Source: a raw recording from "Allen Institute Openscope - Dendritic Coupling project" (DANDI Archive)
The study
Awake, head-fixed mice, free to run on a wheel, watch a screen while a dual-beam two-photon mesoscope records two depths of a visual cortical area at once. The project asks whether coupling between apical dendrites and cell bodies depends on how well visual input matches predictions.

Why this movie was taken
It is one of many recordings, not chosen for what it shows, and may be uneventful. Female mouse 655042 (Cux2-CreERT2;Camk2a-tTA;Ai93, 94 days old), posteromedial visual area (PM). Layer 2/3 pyramidal neurons express GCaMP6f, brighter when calcium rises with activity. Left panel: nominal depth 5 µm; right: 90 µm; both aimed at apical dendrites, possibly with upper somata. A bright cell can ghost at the same spot in the other panel. Natural movies play in their habitual forward direction: 'worms' 0.8–9.8 and 10.8–19.8 s, 'flower' 20.8–29.8 s, 'Touch of Evil' 30.8–39.8 and 40.8–49.8 s, with 1 s blank between. Running speed is listed as 0 cm/s throughout. The clip covers 0–50.12 s in 160 frames; three raw frames (9.5 Hz) are averaged per frame, blurring fast events. Motion-corrected and denoised by the authors; fixed contrast set separately per panel, gamma 0.7; borders trimmed, panels shrunk. Scale not recorded; orientation may be rotated or mirrored.

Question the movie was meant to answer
What activity, if any, appears at each depth during familiar movies and blanks, and is it related between depths?

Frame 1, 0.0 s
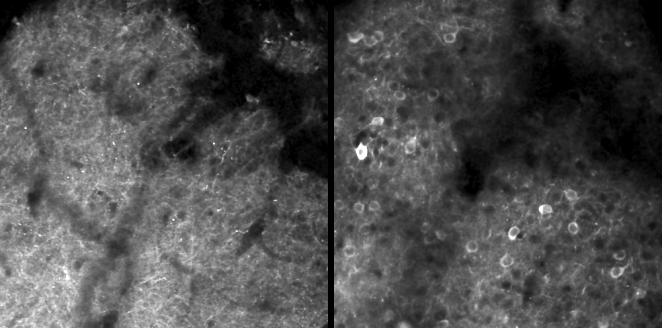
Layer 2/3 pyramidal neurons of area PM send apical dendrites up into layer 1, where their tufts receive feedback and other long-range input, while their basal dendrites and somata lie deeper. In work on similar cells, tuft depolarization and back-propagating spikes can couple the two compartments. The experiment asks whether that coupling depends on how well visual input matches prediction, and here the habitual forward movies should be the well-predicted case.

The shallow plane is a dense felt of fine processes and bright puncta with almost no cell bodies, as expected of layer 1 tufts, and branching blood vessels cross it as unlabelled shadows. The deeper plane clearly includes somata as well as neuropil: GCaMP6f fills the cytoplasm and is mostly excluded from the nucleus, so the cells appear as rings. Dark round gaps are probably non-expressing neurons, glia or small vessels.

The mouse is still and the screen is blank, with 'worms' due at 0.8 s. Most somata are dim, consistent with low calcium, but a few are much brighter. The brightest cell still has a small dark centre, while a neighbour with a thin process looks nearly filled. One frame cannot tell firing from high indicator expression or chronically raised calcium; only later change can.

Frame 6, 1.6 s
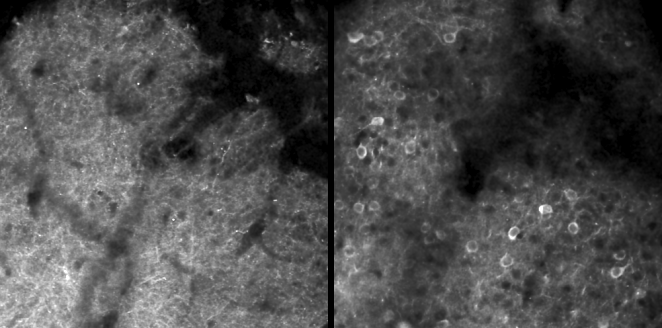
The brightest soma in the deeper plane is clearing calcium after a bout of firing, which settles the question left open for this cell: its brightness was a transient, not just high indicator expression. GCaMP6f in it dims at every step, from a near-saturated body at 0.0 s to an ordinary ring around a dark nucleus at 1.6 s, most of the drop coming in the first second. Pumps and exchangers are probably removing the calcium while the indicator releases its own. The slow fall suggests a burst rather than one spike, though display clipping hides the true peak.

The decline was under way before 'worms' began at 0.8 s, so the movie did not trigger this event. The neighbour with the thin process and the two bright somata across the vessel gap hold steady, pointing to strong expression or sustained calcium. No clear population response follows movie onset, and the tufts show no matching decay, although this cell's own tuft cannot be identified.

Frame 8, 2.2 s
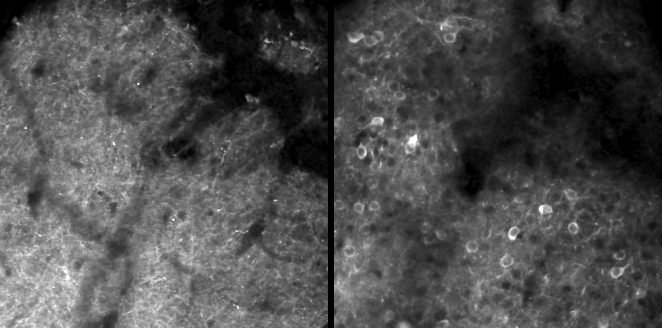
Two structures in the deeper plane switch on almost together, which is a rapid calcium rise in a sparse few elements rather than a population response. Next to a previously dim ring-shaped soma, a compact, pointed body brightens slightly by 1.9 s and is display-saturated at 2.2 s. The ring stays distinct with a darker nucleus, so the signal probably belongs to an abutting soma or thick apical dendrite. Near the top of the field, another small body beside a different ring lights up only at 2.2 s, along with fine processes that look like its dendrites.

Such steep rises probably reflect bursts opening voltage-gated calcium channels, though a local dendritic event is possible where no soma is resolved. Both come over a second into 'worms', so a response to movie content is plausible, but spontaneous firing is equally possible without repeats. The layer 1 tufts show no clear matching change, perhaps because these cells' tufts are lost in the dense neuropil.

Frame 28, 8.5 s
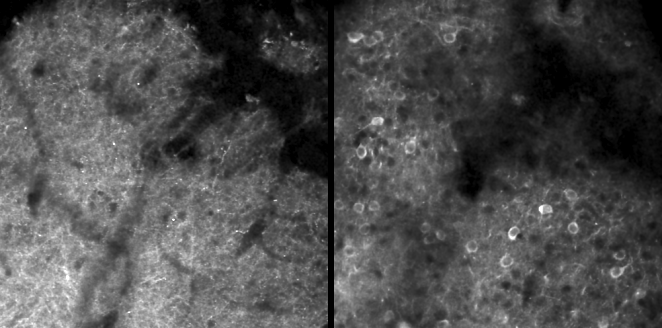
The two structures that switched on together fire a second time before going quiet, so their pairing now looks less like chance. Calcium in the pointed body beside the ring-shaped soma falls to baseline by 3.8–4.1 s, jumps again by 4.4 s, is lower at 5.4 s and is near baseline by 6.0 s. The small body near the top of the field and its fine processes follow the same sequence and rise higher than the first time. Renewed calcium entry after full clearance means a new burst. The two probably share an input, perhaps tied to 'worms', or belong to one spontaneously co-active group; only repeats could separate these.

This second burst has a layer 1 counterpart. A thin, beaded process near the vessel edge, laterally close to the top body but differently shaped, rises at 4.4 s, peaks with it at 4.7 s and has faded by 5.4 s. It could be that cell's tuft; it did not visibly respond to the weaker first burst, perhaps because a few back-propagating spikes bring too little calcium so far out.

From 8.2 to 8.8 s a diffuse, lobed patch appears under the vessel-shadowed zone, about 7.4 s into 'worms', probably a poorly resolved soma or dendrites becoming active. The shallow plane shows no matching signal there, so it is not a ghost. The steadily bright somata barely change.

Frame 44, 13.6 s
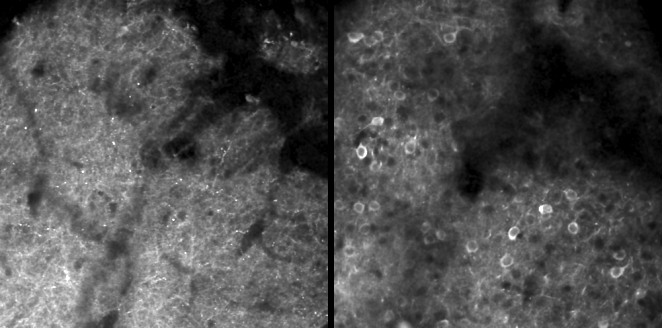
The ring-shaped soma that was clearing calcium at the start of the clip fires again, so it is an intermittently active cell rather than one with fixed high expression. This is a different ring from the one beside the pointed body. It is a modest ring at 9.5 s, already display-saturated in the next view at 9.8 s, peaks at 10.1 s and is nearly a normal ring by 11.0 s, so calcium entered quickly and was largely cleared within about a second. Both large events fall around a blank, and this one starts at the end of 'worms' to within the frame averaging, so a response to movie offset, late movie content or spontaneous firing are all open. The cell brightens more weakly again at 13.6 s.

During the blank, at 10.4 s, several compact spots and a short process light in layer 1, and the pointed body brightens moderately by 10.7 s. The spots do not lie over the ring-shaped soma. The pair does not repeat its strong first burst at 12.0–12.6 s, about the matching moment of the second 'worms', which weakens a reliable stimulus-locked explanation. The lobed patch is gone by 9.5 s.

At 13.6 s, scattered puncta and a short process brighten in layer 1, partly over the firing soma's side of the field. They could be its tuft, but one coincidence cannot show that; other cells' dendrites are equally possible.

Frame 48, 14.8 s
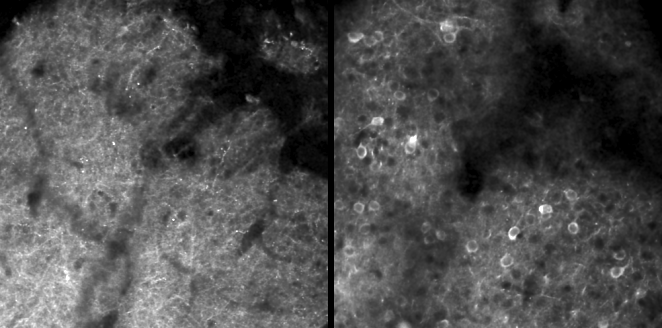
The two paired structures fire together again, and so does their candidate partner in layer 1. Calcium in the pointed body climbs from 13.6 s, while the small body near the top of the field with its fine dendrites follows by 13.9 s; both peak around 14.2 s. At 14.8 s the top body is easing, but the pointed body is still near its peak. The thin, beaded layer 1 process near the vessel edge rises and fades with the top body, as it did at 4.7 s. It lies laterally close to that body but has a different shape, so it is not a simple ghost. The repeat makes it a good candidate for that cell's tuft, invaded by back-propagating spikes or driving the soma itself. In layer 2/3 cells of motor cortex most dendritic calcium transients coincide with whole-cell events [PMC6821494]. Shared input to another cell's dendrite would look similar, and this frame rate cannot show which compartment led.

The ring-shaped soma that fired at 9.8 s was already dimming by 13.9 s, so this process fits the pair better than that cell. The burst starts about 3 s into 'worms', roughly half a second earlier than the pair's second burst in the first showing. That partly revives a stimulus-linked explanation, although the first burst did not repeat.

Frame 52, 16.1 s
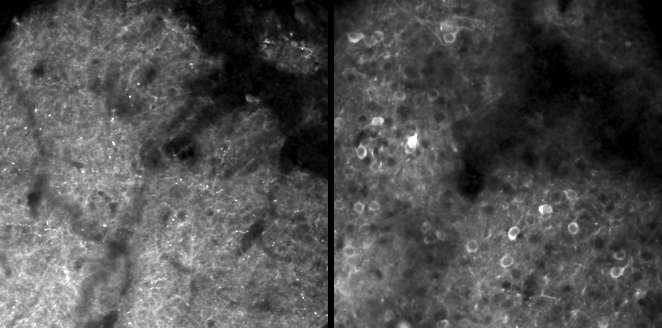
The paired structures now part company: the pointed body beside the ring-shaped soma fires again strongly, while the small body near the top of the field barely re-rises. Calcium in the pointed body clears to a small spot by 15.4 s, re-enters by 15.8 s and saturates the display at 16.1 s. The top body declines until 15.8 s and shows only a slight rise at 16.1 s, so the two probably share some input but are not the same neuron or rigidly coupled. About 5 s into 'worms', this burst has no clear counterpart in the first showing, which favours spontaneous or variable drive.

At 16.1 s many layer 1 puncta brighten across the field, including a beaded row toward one edge, and thin processes brighten in the deeper plane. The spread suggests dendrites of several neurons joining a wider event, though slight axial motion could bring puncta into focus. The earlier process by the vessel re-rises hardly at all, like the top body, so it fits that cell better than the pointed one.

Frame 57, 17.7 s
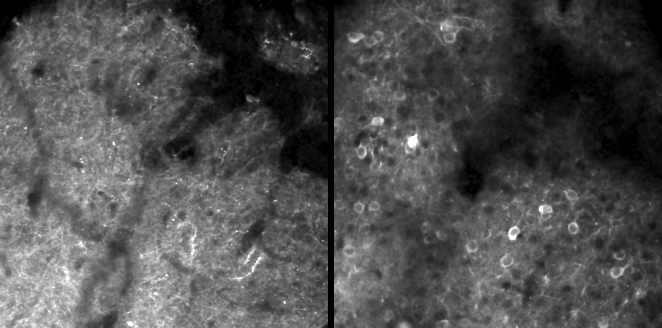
Layer 1 tuft branches now light up as two separate, extended calcium events. At 16.7 s a straight segment and several short branches beside the vessel brighten, then fade sharply by 17.0 s. In the deeper plane a faint rounded body in the vessel shadow, laterally close to these branches, brightens from 16.4 s, peaks at 16.7 s and fades with them. Both had done the same more weakly at 6.6 s. Two matched events make this body a good candidate for their parent soma or trunk; both fall about 5.8 s into 'worms', so its drive may be tied to the movie.

A different set rises faintly at 17.3 s and strongly at 17.7 s: a winding beaded process and two near-parallel branches farther from the vessel. Signal along whole branches rather than single puncta suggests regenerative dendritic entry or back-propagating spikes, and the synchrony hints at one neuron's tuft, though the branches are not visibly joined. A previously steady soma across the vessel gap looks more filled at 17.7 s. It lies laterally close to the winding process, making it a plausible but unproven parent; the different shapes argue against a ghost. The top body also brightens modestly.

The pointed body stays near display saturation throughout, suggesting repeated firing. Its persistence does not track either brief layer 1 event.

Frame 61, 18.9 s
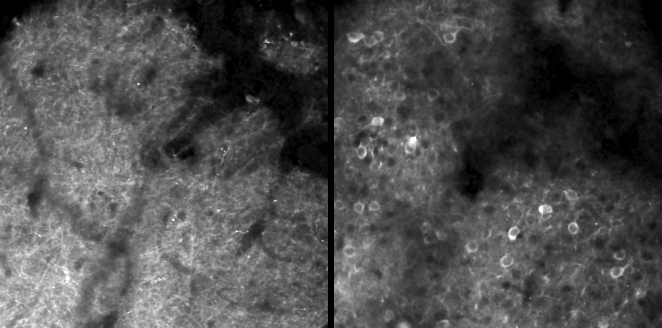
The layer 1 branches clear their calcium within about half a second, but not in step. The winding process and the outer of the two near-parallel branches have dimmed sharply by 18.0 s, while the inner branch is still rising to its peak; all are much fainter by 18.3 s. This fast decline fits a brief calcium entry without sustained firing. The staggered timing weakens my suggestion that synchrony points to one tuft: these could be different neurons' dendrites, or branches of one tuft with locally different calcium entry.

In the deeper plane, the lobed patch under the vessel shadow returns, peaking at 18.3 s and almost gone by 18.9 s. It starts about 7.4 s into 'worms', as it did in the first showing, so this small structure has now fired at the same moment of both. That is the closest repeat so far and favours drive locked to the movie, though two showings are few. The soma across the vessel gap regains a darker nucleus as the branches fade, so it remains a possible parent. The top body peaks at 18.0 s, after the branches, and fades by 18.9 s. The pointed body stays near saturation until 18.6 s, then shrinks, so its prolonged activity is probably ending. 'Worms' is still playing, so the end of the movie cannot explain these declines.

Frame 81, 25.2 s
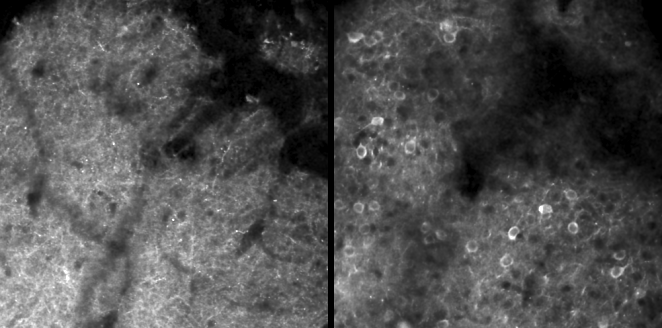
The intermittently active ring-shaped soma fires again as 'worms' ends. Its calcium is modest at 19.5 s, saturates the display at 19.9 s with the nucleus still dark, peaks at 20.2 s and is back to its usual level by about 21.2 s. Large events at the ends of both 'worms' showings now favour a response to movie offset, or to late content shared by both; spontaneous firing is less likely but not excluded. The end of 'flower' can help separate offset from content.

The pointed body has gone quiet by 19.9 s, but during the blank it and the top body fire together once more, rising at 20.2 s, peaking at 20.5 s and fading by about 21.2 s. So their pairing is loose rather than lost, and their activity does not need a movie on the screen. No population response marks the start of 'flower', although one small body at the vessel edge brightens from the blank into its first half second.

By 24.3 s the top body and its long fine dendrites brighten again, peak at 24.6 s and are fading at 25.2 s, this time without the pointed body. The beaded layer 1 process near the vessel edge rises and falls with them for a third time, which strengthens it as that cell's tuft, though no connection is visible. A small elongated body nearby also brightens at 24.3–24.6 s.

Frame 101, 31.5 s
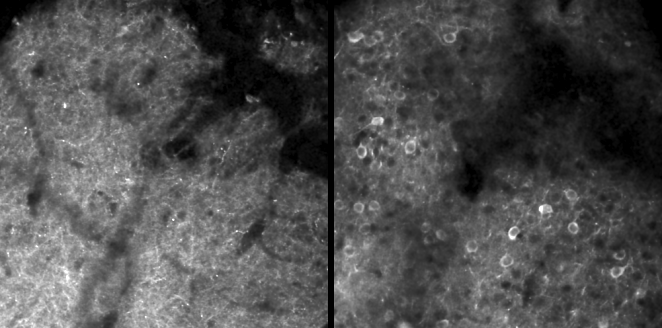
The ring-shaped soma shows no event as 'flower' ends: its calcium stays flat from 29.0 s to 31.5 s. This weakens my suggestion of a general offset response. Late 'worms' content or spontaneous firing now fits better, though one ending cannot settle it.

Instead, layer 1 has a new two-step event around this blank. At 29.9 s several short branches and spots scattered across the shallow plane light; at 30.9 s, just after 'Touch of Evil' starts, some relight and further branches and spots join on one side, fading by 31.8 s. A compact spot at that lateral edge of the deeper plane rises at the same two moments, and an oblique process near it brightens slightly at the second. The shared timing suggests one or a few neurons whose somata lie out of view. The deeper plane shows no clear population response to the new movie.

The top body has nearly cleared its calcium by 26.2 s. At 26.5–26.8 s the vessel-side branches of 16.7 s relight with their faint deeper body, about 5.9 s into 'flower', and the small elongated body brightens again. By 28.4 s a diffuse, broad patch brightens near the filled soma with the thin process, fading by 30.3 s; it is probably a slightly out-of-focus soma. Elongated layer 1 processes far across the field light with it at 28.4 s, but are too distant for a confident pairing.

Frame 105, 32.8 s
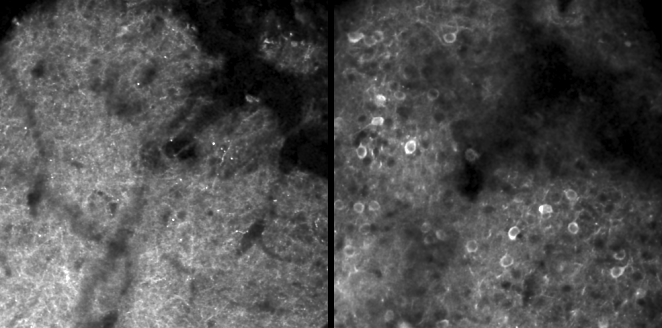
A second ring-shaped soma, the one that abuts the pointed body, fires for the first time about 1.7 s into 'Touch of Evil'. Its calcium is low at 32.2 s, rises sharply by 32.5 s and is slightly higher at 32.8 s, probably a burst. The pointed body had flashed six or more times earlier without filling this ring, which supports the view that they are separate cells. The other ring-shaped soma, active near the ends of 'worms', stays quiet.

Two other somata join within about a third of a second. A cell near the filled soma with the thin process goes from a faint haze to a bright, compact body by 32.8 s, probably the source of the diffuse patch at 28.4 s. A previously almost invisible cell at the vessel edge emerges as a dim ring. This is a small co-active group rather than a population response, while the filled soma stays steady.

In layer 1, scattered puncta near the larger vessel begin to brighten by 32.2 s, just before the somata, and are bright at 32.8 s. They do not lie over the active somata, so their parent cells remain unknown. A bright short process beside a small vessel is unchanged, which suggests strong expression rather than an event.

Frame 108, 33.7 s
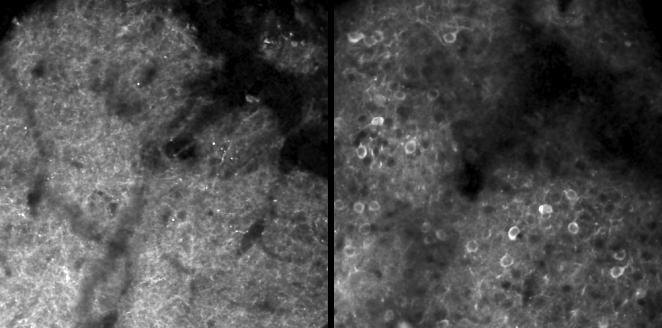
The three co-active somata now clear their calcium, so their joint activity was brief and ended while 'Touch of Evil' was still playing. They do not decline in step. The ring-shaped soma beside the pointed body loses most of its extra signal by 33.1–33.4 s, while the cell at the vessel edge is still a clear ring at 33.1 s and then fades sharply by 33.4 s. The compact cell near the filled soma fades more gradually to a diffuse haze at 33.7 s. The first ring's quick fall suggests that calcium entry had stopped, leaving extrusion, buffering and indicator unbinding to shape the decay. The stagger could reflect different spike endings or calcium loads, so loosely shared input is more likely than tight coupling, and coincidence remains possible.

In layer 1, most puncta near the larger vessel peak at 33.1 s and are easing but still bright at 33.7 s, so they outlast the ring-shaped soma. Their course overlaps that of the vessel-edge and compact cells, which keeps a link to those two open, but they lie away from both. The short process beside the small vessel does not change.

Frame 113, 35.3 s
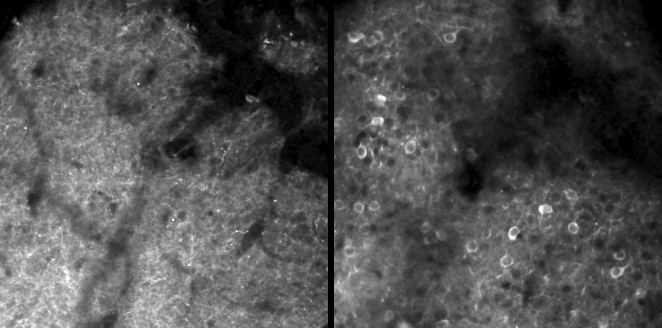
Two of the three cells that were co-active at 32.8 s fire together again, this time without the ring-shaped soma beside the pointed body. The compact cell near the filled soma is a faint haze at 34.7 s, rises slightly by 35.0 s, then nears display saturation by 35.3 s, a steep calcium entry that suggests a burst. In the same step the cell at the vessel edge re-emerges as a dim ring, while the ring-shaped soma stays at its usual level. A second pairing within about 2.5 s makes coincidence less likely for these two and points to shared drive, perhaps from 'Touch of Evil' or from spontaneous activity. The filled soma remains steady.

In layer 1, the puncta near the larger vessel have faded to baseline by about 35.0 s, before this somatic rise, and do not join it. They accompanied the first joint event but not the second, which weakens them as tuft partners of these cells. No other new tuft signal accompanies the rise, and the short process beside the small vessel is still unchanged.

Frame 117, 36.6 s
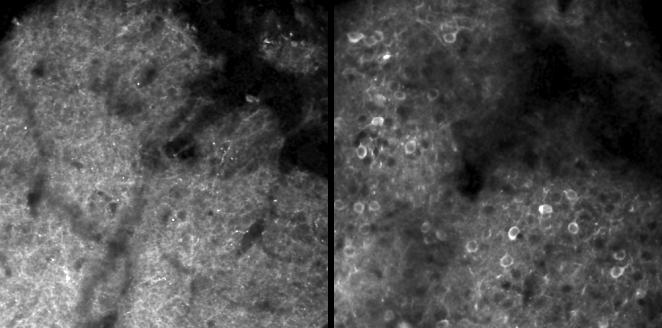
The two co-active cells end their second joint event, again out of step. The cell at the vessel edge keeps its dim ring through 35.6 s and is nearly gone by 35.9 s, while the compact cell is still bright then and fades to haze by 36.6 s. The same order followed their first event, suggesting the compact cell takes on more calcium or fires longer under a shared drive.

As it fades, a small elongated body on its far side from the filled soma brightens steeply between 36.2 and 36.6 s. This is the body that lit twice during 'flower', the second time about 6 s into that movie; it now fires 5.8 s into 'Touch of Evil'. It has no clear nucleus, so it may be a soma's edge or a thick dendrite. The top body also brightens briefly beside its ring, peaking just before, at 36.2 s.

At 35.9 s, short wavy layer 1 processes and small spots in the deeper plane light briefly at roughly matching lateral positions. Their different shapes argue against a ghost, so they may be parts of the same apical dendrites, though no connection is visible.

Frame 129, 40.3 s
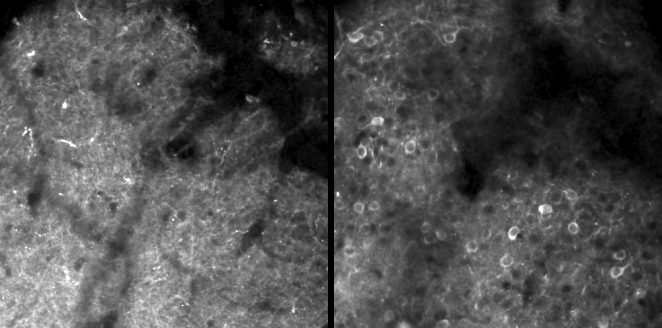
After a short quiet spell the compact cell near the filled soma brightens a third time in this showing, but weakly, at 38.1–38.8 s, without the vessel-edge cell. At 38.1 s elongated layer 1 processes far across the field also light, the same ones that lit with its weak event at 28.4 s. They did not join its two stronger bursts, so they are unlikely to be its tuft.

By 40.3 s, 0.5 s after 'Touch of Evil' ends, layer 1 dendrites undergo one of the largest synchronous calcium events of the clip, comparable to 16.7 and 17.7 s. Separate branch segments and compact spots brighten together across one side of the shallow plane, while vessels and steady puncta stay in place, so a focus shift is unlikely. Many of these branches already lit at 29.9–31.2 s, after 'flower' ended and 'Touch of Evil' began. In the deeper plane the same compact spot and oblique process at that lateral edge brighten again. A set of branches and a deeper spot that recur together, twice, probably belong to one or a few neurons whose somata lie deeper or outside the field, with calcium entering through back-propagating spikes or a dendritic spike. Both events fall near a movie's end, so an offset response is possible for this neuron, though spontaneous activity is not excluded.

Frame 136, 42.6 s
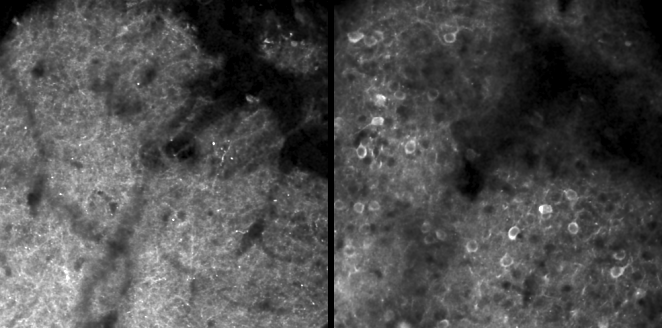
The compact cell near the filled soma and its partner at the vessel edge become active together again, at nearly the same moment of 'Touch of Evil' as before. The compact cell is hazy at 42.2 s and bright by 42.6 s, as the partner emerges as a dim ring, about 1.8 s into this showing; their first joint event was seen 1.7–2.0 s into the first. This favours shared drive from movie content over purely spontaneous activity, although two showings are few and the compact cell has tended to fire every three seconds or so. A repeat near 45.3 s, matching their second event, would test it. The ring-shaped soma beside the pointed body, which joined the first time, does not fire, so its response is less reliable.

The large layer 1 event clears: its branches remain bright at 40.7 s, are faint traces by 41.0 s and nearly gone by 41.6 s. The oblique process and compact spot at the deeper plane's edge fade with them, supporting a shared parent. By 41.6 s a different curved row of layer 1 puncta lights and fades within a second, with no deeper match. Puncta beside the larger vessel brighten from 41.9 s, again slightly before the somata, as they did before the first joint event. They do not lie over these cells, so any link remains speculative.

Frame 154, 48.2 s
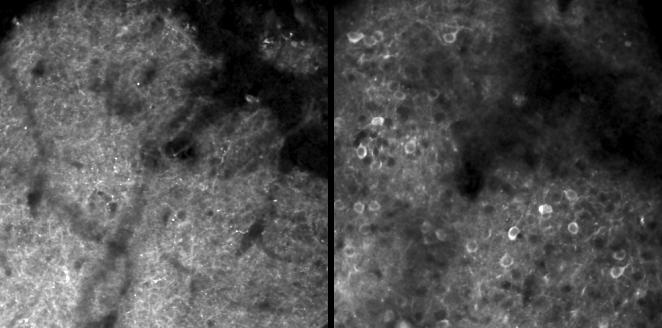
The compact cell near the filled soma fires again when predicted, which gives moderate support to drive by 'Touch of Evil'. Its calcium falls to haze by 43.5 s, is near baseline by 44.4 s and is bright again at 45.4 s, about 4.6 s into this showing versus 4.5 s in the first. The cell tends to fire at roughly three-second intervals, however, so the second match may follow from the first, and its weaker third event is not repeated. Its partner at the vessel edge shows at most a faint rise, so its coupling is looser.

The small elongated body that lit at 36.6 s fires again from 46.6 s and stays bright to 47.6 s. Both onsets come 5.8 s into 'Touch of Evil', and it also lit about 6 s into 'flower'. A lobed patch under the vessel shadow returns at 48.2 s, 7.4 s into this movie, exactly as in both 'worms' showings. These cells therefore recur at a set time into different movies, which points to shared timing or structure rather than one movie's content.

In layer 1, the vessel-side branches of 16.7 s relight at 46.6 s together with the faint rounded body in the deeper plane, their fourth joint event since 6.6 s. This is a second good candidate pair across the two depths.

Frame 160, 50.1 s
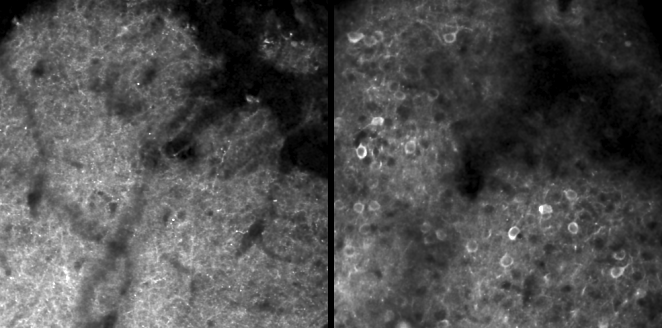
The ring-shaped soma near the filled cell, the one that fired around the ends of 'worms', fires once more as the second 'Touch of Evil' ends. Calcium in its cytoplasm stays near the usual level through 49.5 s, rises steeply by 49.8 s and is already easing at 50.1 s, while the filled soma stays steady. Frame averaging cannot place the onset before or after the 49.8 s offset. Similar events came near the ends of both 'worms' showings, but no matching one was seen after 'flower' or the first 'Touch of Evil', so an offset response remains possible but unreliable, and spontaneous firing could also explain it.

The lobed patch under the vessel shadow clears by about 49 s, a brief event. In layer 1, a beaded row of puncta beside the larger vessel is brightest around 48.9–49.2 s and fades as the soma fires, so this somatic burst did not cause it. Across the clip, activity is sparse at both depths. A few layer 1 branches recur with deeper structures, but none is seen to join its partner, so these pairings remain likely rather than proven.

